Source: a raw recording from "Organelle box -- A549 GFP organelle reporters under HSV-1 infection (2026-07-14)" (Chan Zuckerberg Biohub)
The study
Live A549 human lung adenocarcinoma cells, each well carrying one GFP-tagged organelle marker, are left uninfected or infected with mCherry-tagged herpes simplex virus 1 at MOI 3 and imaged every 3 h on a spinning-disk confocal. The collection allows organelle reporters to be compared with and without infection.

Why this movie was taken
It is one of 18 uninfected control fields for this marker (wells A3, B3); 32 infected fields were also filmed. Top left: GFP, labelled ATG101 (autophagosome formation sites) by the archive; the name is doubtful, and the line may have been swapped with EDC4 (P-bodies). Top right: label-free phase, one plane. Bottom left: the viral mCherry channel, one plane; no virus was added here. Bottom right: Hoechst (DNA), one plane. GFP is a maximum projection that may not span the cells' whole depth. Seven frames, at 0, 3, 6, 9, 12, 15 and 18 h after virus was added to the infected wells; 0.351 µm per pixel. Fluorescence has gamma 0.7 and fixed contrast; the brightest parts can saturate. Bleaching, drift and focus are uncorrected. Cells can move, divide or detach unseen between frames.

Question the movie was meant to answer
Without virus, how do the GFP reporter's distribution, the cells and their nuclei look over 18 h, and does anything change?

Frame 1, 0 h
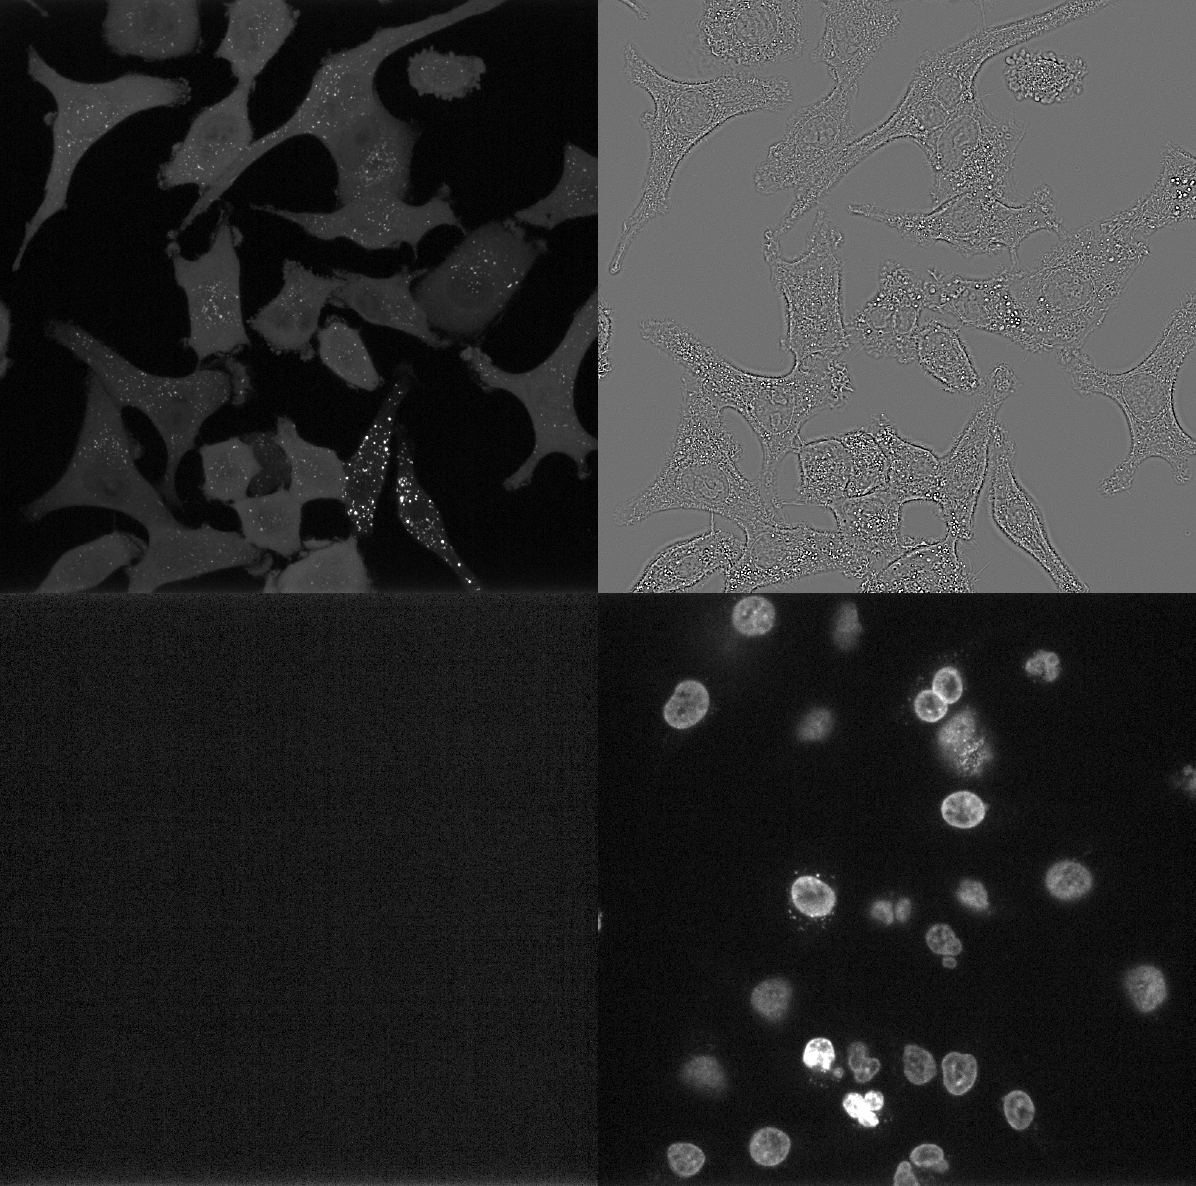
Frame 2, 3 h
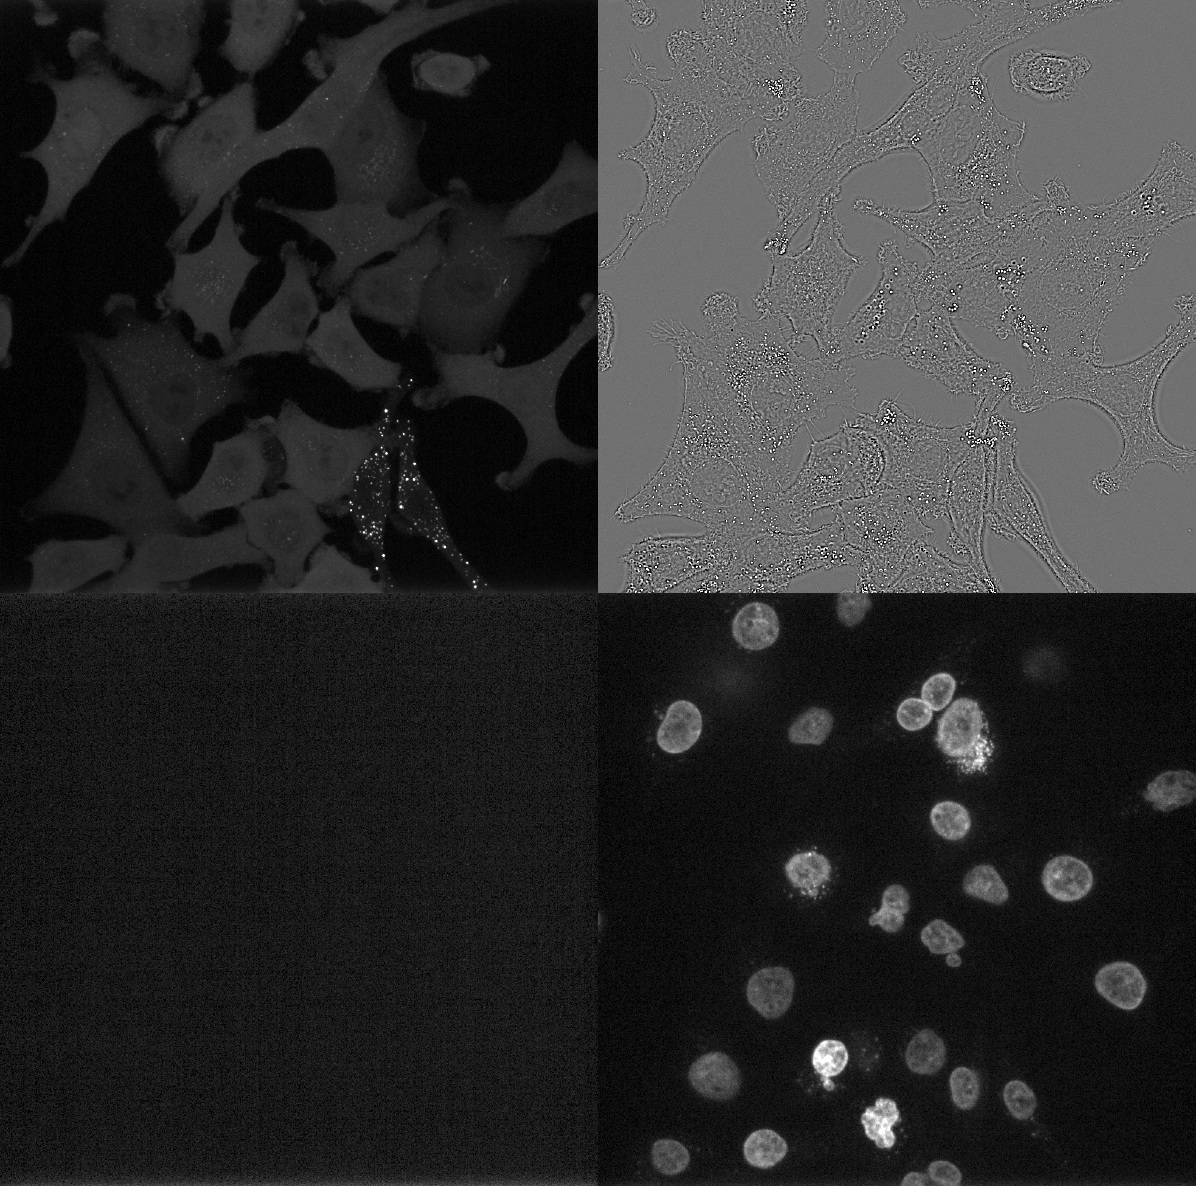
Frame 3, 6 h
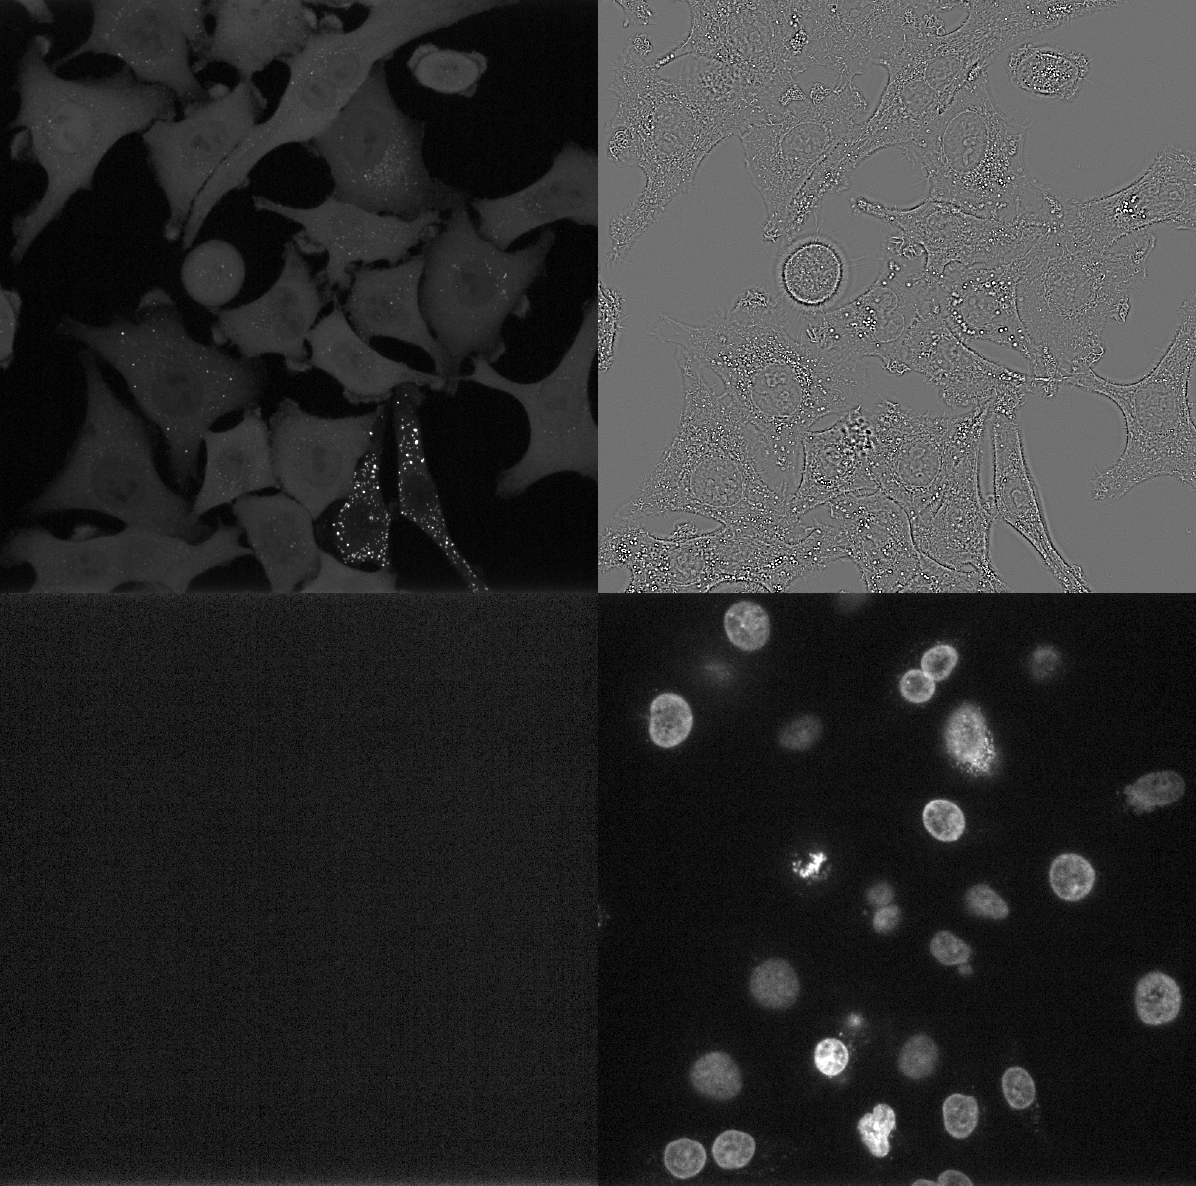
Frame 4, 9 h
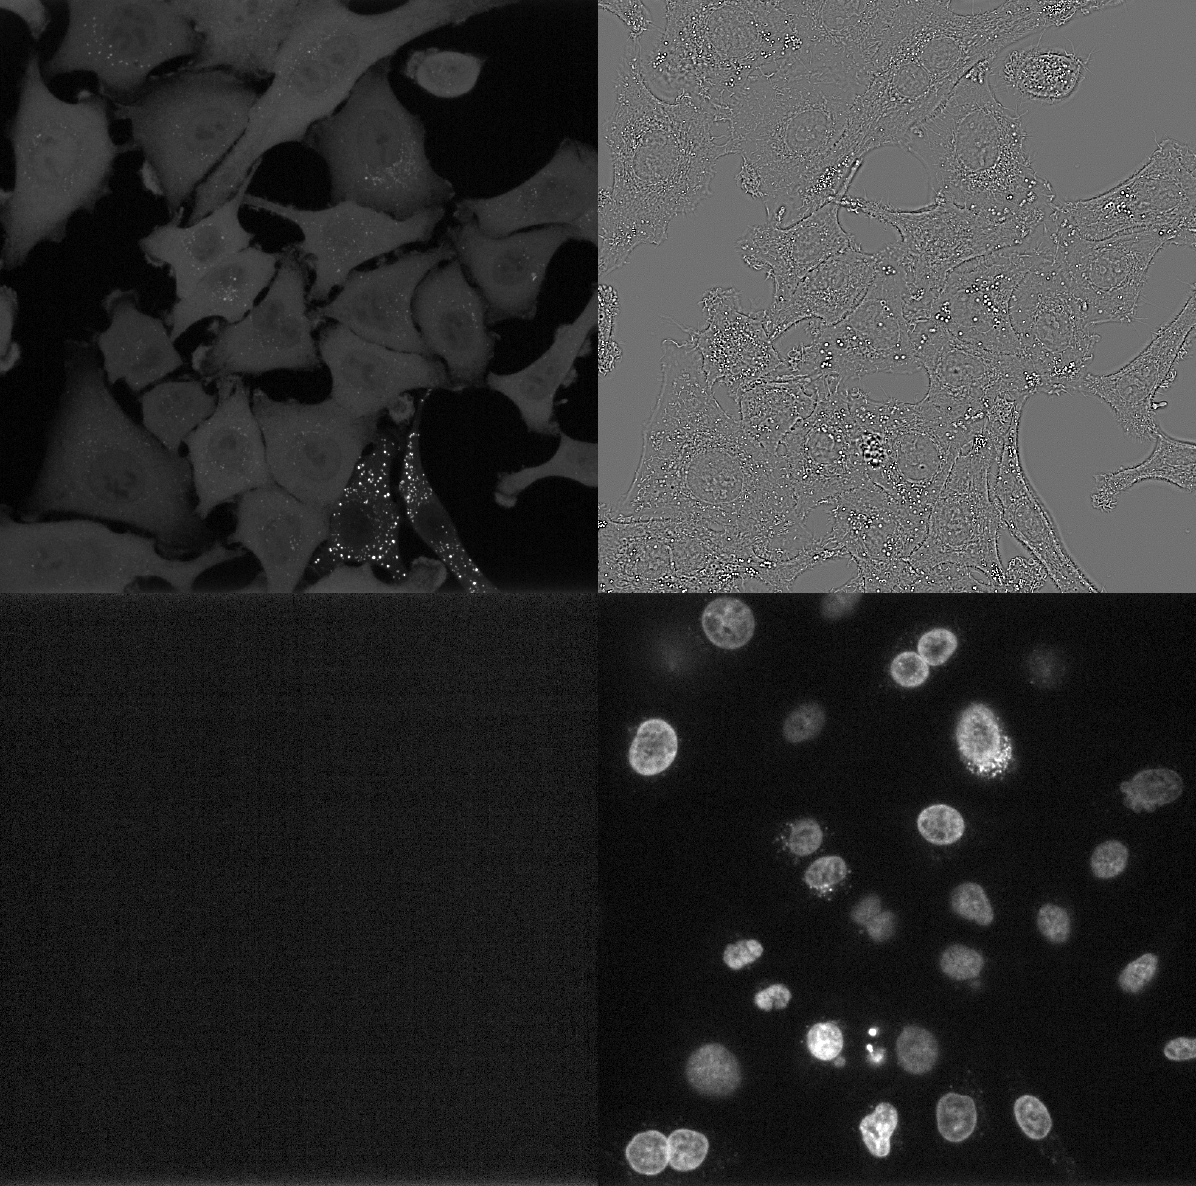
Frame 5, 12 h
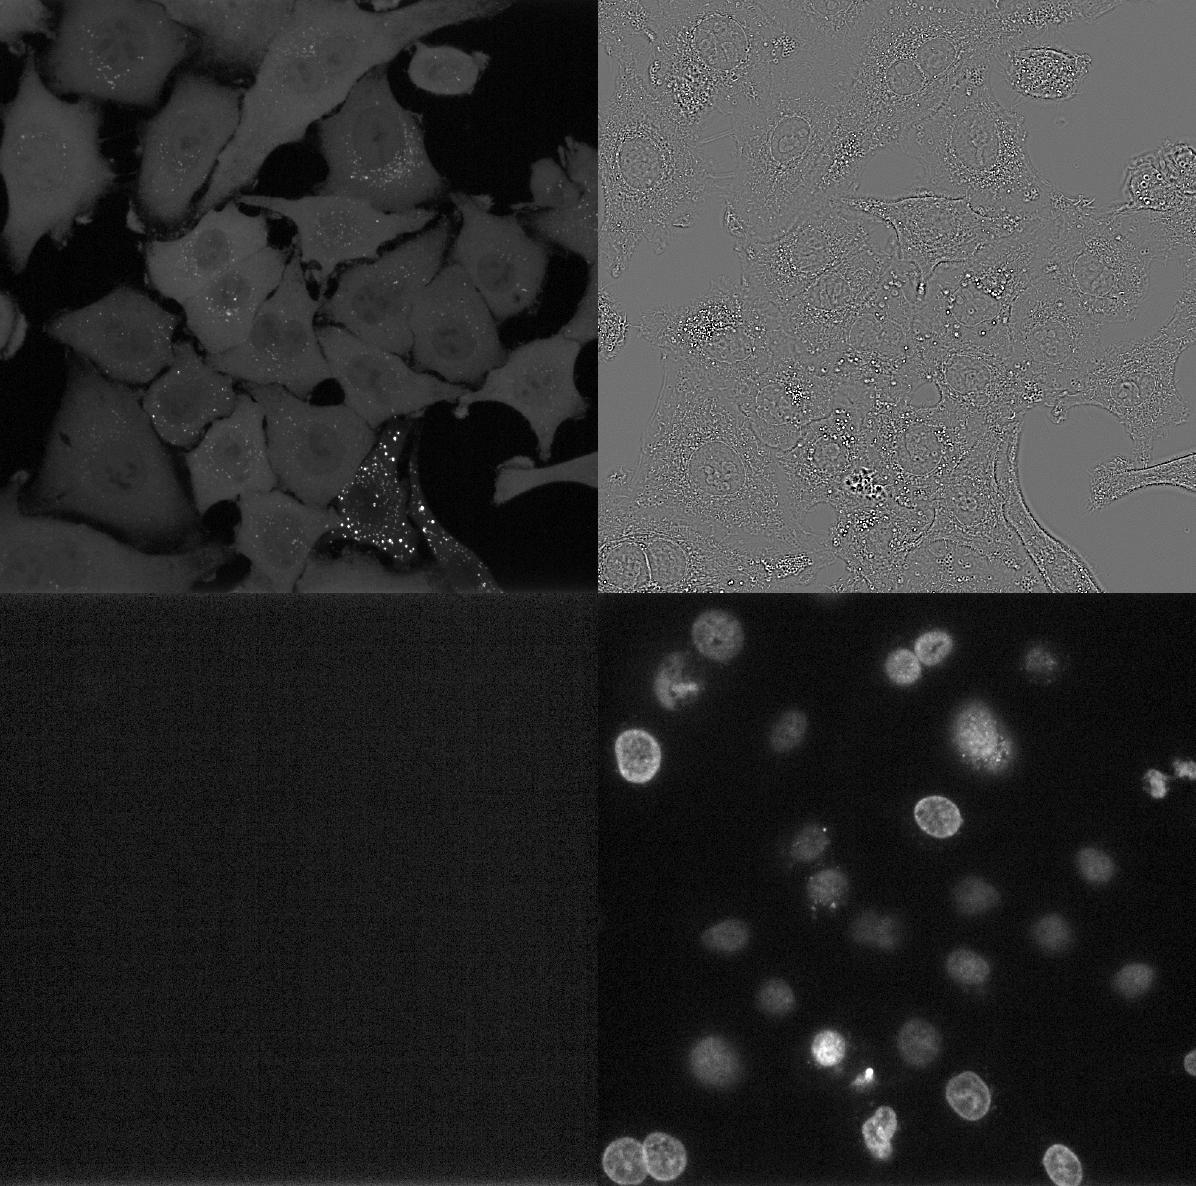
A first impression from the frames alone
A bright-foci, dim-cytoplasm reporter state is inherited through division. Seen: two adjacent cells hold large foci over a dim cytoplasm from 0 h. They keep them while the other cells lose most foci. The left cell divides between 12 and 15 h, and both daughters carry many bright foci at 15 and 18 h. Known: P-bodies are reported to dissolve in mitosis, and autophagosome formation is repressed then, so foci would normally need to re-form. Inference: the cells probably share a stable trait such as reporter level, an aggregating fusion product or a subclone. The dim cytoplasm suggests that the reporter partitions into foci rather than simply being more abundant. Only one division supports inheritance, and mitosis itself was not seen.

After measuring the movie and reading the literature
Rare spotted cells, both daughters spotted too
Four cells measured in two of five fields keep much of their green reporter in bright spots over a dim background, none was seen to switch in 18 hours, and in the one division seen both daughters were spotted, which may mean a variant or mixed-in cell lineage, though that cause is untested.

What decides the cause cannot be tested here: there is no genotype, no co-stain, no comparison with the plate's other lines, and only one division.

Two adjacent cells in this uninfected field carry many bright round foci over a cytoplasm about half as bright as that of other cells, from first frame to last. They are 2 of 26 measured nuclei at 0 h. On average 18-39% of their GFP lies in foci, against about 0.1-1.5% in the typical cell. Mean total GFP is not higher. The diffuse GFP is also more excluded from the nucleus (0.68 versus 0.88 in equally dim cells), so this is probably a different form of the reporter rather than more of it (inference).

The left cell divides between 12 and 15 h: one nucleus becomes two of half the area. Foci share is 0.249 in the mother and 0.257 and 0.249 in the daughters. Mitosis was not filmed, so foci may have passed through intact or dissolved and re-formed. Ordinary cells lose most of their foci by 3 h, with a partial return at 12 h; all four control fields show the early fall.

The rare class recurs in 2 of 5 other movies: two cells in C3_8 and one at the edge of D3_9. Over five fields, 4 of 166 nuclei at 0 h are punctate, and 1,007 linked steps contain no switch. With a threshold scaled to each cell's brightness, however, the classes nearly touch here and overlap in C3_8. The two C3_8 cells are not each other's nearest neighbours, so common ancestry of the pairs is weakly supported. Projection could exaggerate the foci but treats touching cells alike.

The most likely reading is a rare lineage in the culture, a variant subclone or cells of another GFP line mixed in (about 65% together). Persistence, two punctate daughters and the different diffuse pool fit. The archive already doubts this line's identity. A long-lived physiological state (18%) or autofluorescent granules (10%) remain; in C3_8 the foci fade and have a slight late Hoechst excess. Both C3_8 cells stayed mCherry-negative while 24 of 29 others became positive, a lead only.

The record does not mention the pattern. The nearest paper opened, PMC3534667, saw P-bodies dissolve before mitosis and re-form after it with no memory of number. These data do not contradict it; what is new is only this instance.

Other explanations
1) A slowly varying physiological state (stress, autophagy block, metabolic state) lasting a cell cycle and shared by sisters, about 18%. For: foci number and share vary, the classes overlap under a relative threshold. Against: the early field-wide change in foci moved no cell between classes, and nuclear GFP also differs. 
2) Cells with little or no tag showing autofluorescent granules or engulfed GFP debris, about 10%. For: dim cytoplasm, partly perinuclear spots; in C3_8 spots fade (summed 168 to 50) and Hoechst is a little higher on foci at late frames (24.3 v 21.1 at 15 h, 27.6 v 21.2 at 18 h). Against: in the main field mCherry and Hoechst on foci differ from their surroundings by at most 2 grey levels. The autofluorescence spectrum is untested. 
3) Memory of a condensed state through mitosis in genetically identical cells, about 5%. For: equal foci share in mother and daughters. Against: nothing here requires it, and reporter identity is unknown. 
4) Display, focus, drift, projection or saturation artefact, about 1-2%. A maximum projection makes foci stand out and could exaggerate their number, but touching cells projected in the same way differ. 
Simple over-expression is disfavoured by mean total GFP at or below that of other cells. Passing on intact foci versus dissolving and re-forming cannot be told at 3 h spacing.

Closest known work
PMC3534667 (passages opened) is nearest: live GFP-Dcp1a U2OS cells filmed every 6 min. P-bodies disappear around nuclear envelope breakdown and re-form afterwards, with no correlation in number between mother and daughters. Same: foci before and after division. Different: here a rare high-foci class carries over in one division; mitosis was not filmed and the marker is uncertain, so there is no contradiction. 
PMC9987799 (passages opened): EDC4 lacking its N-terminus still forms P-body-like dots; it shows an altered product could make foci but reports no lineage. 
PMC12346671 (abstract only, a check, not opened): knock-in pools, clonal variability and random integration; same general kind of cause. 
PMC7932692 (abstract only, a check, not opened): non-genetic inheritance of traits in bacteria, a general parallel. 
Left as new: only this instance, a rare punctate class in this A549 reporter line with one division.

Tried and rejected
Saturation, focus, bleaching, drift and display as causes: rejected because touching cells in the same frame differ. Saturated foci pixels are 6-9% here and at most 20% in C3_8. Dimness alone as the cause of the low nuclear ratio: rejected against equally dim cells. Greater total reporter: not found. Bleed-through: not found in the main field; small late Hoechst excess in C3_8. Kinship from closeness: weak in A3_1, not supported as nearest neighbours in C3_8. Positive control for foci detection: it finds ordinary foci in bright cells, such as 99 spots in one B3_1 cell at 0 h; that cell and three others in B3_6 exceed 0.06 at 0 h only and were treated as the early transient foci. Foci through mitosis: an ordinary cell rounded at 6 h, with condensed DNA, still shows a few foci and its two apparent daughters have the ordinary pattern; no punctate cell was caught in mitosis.

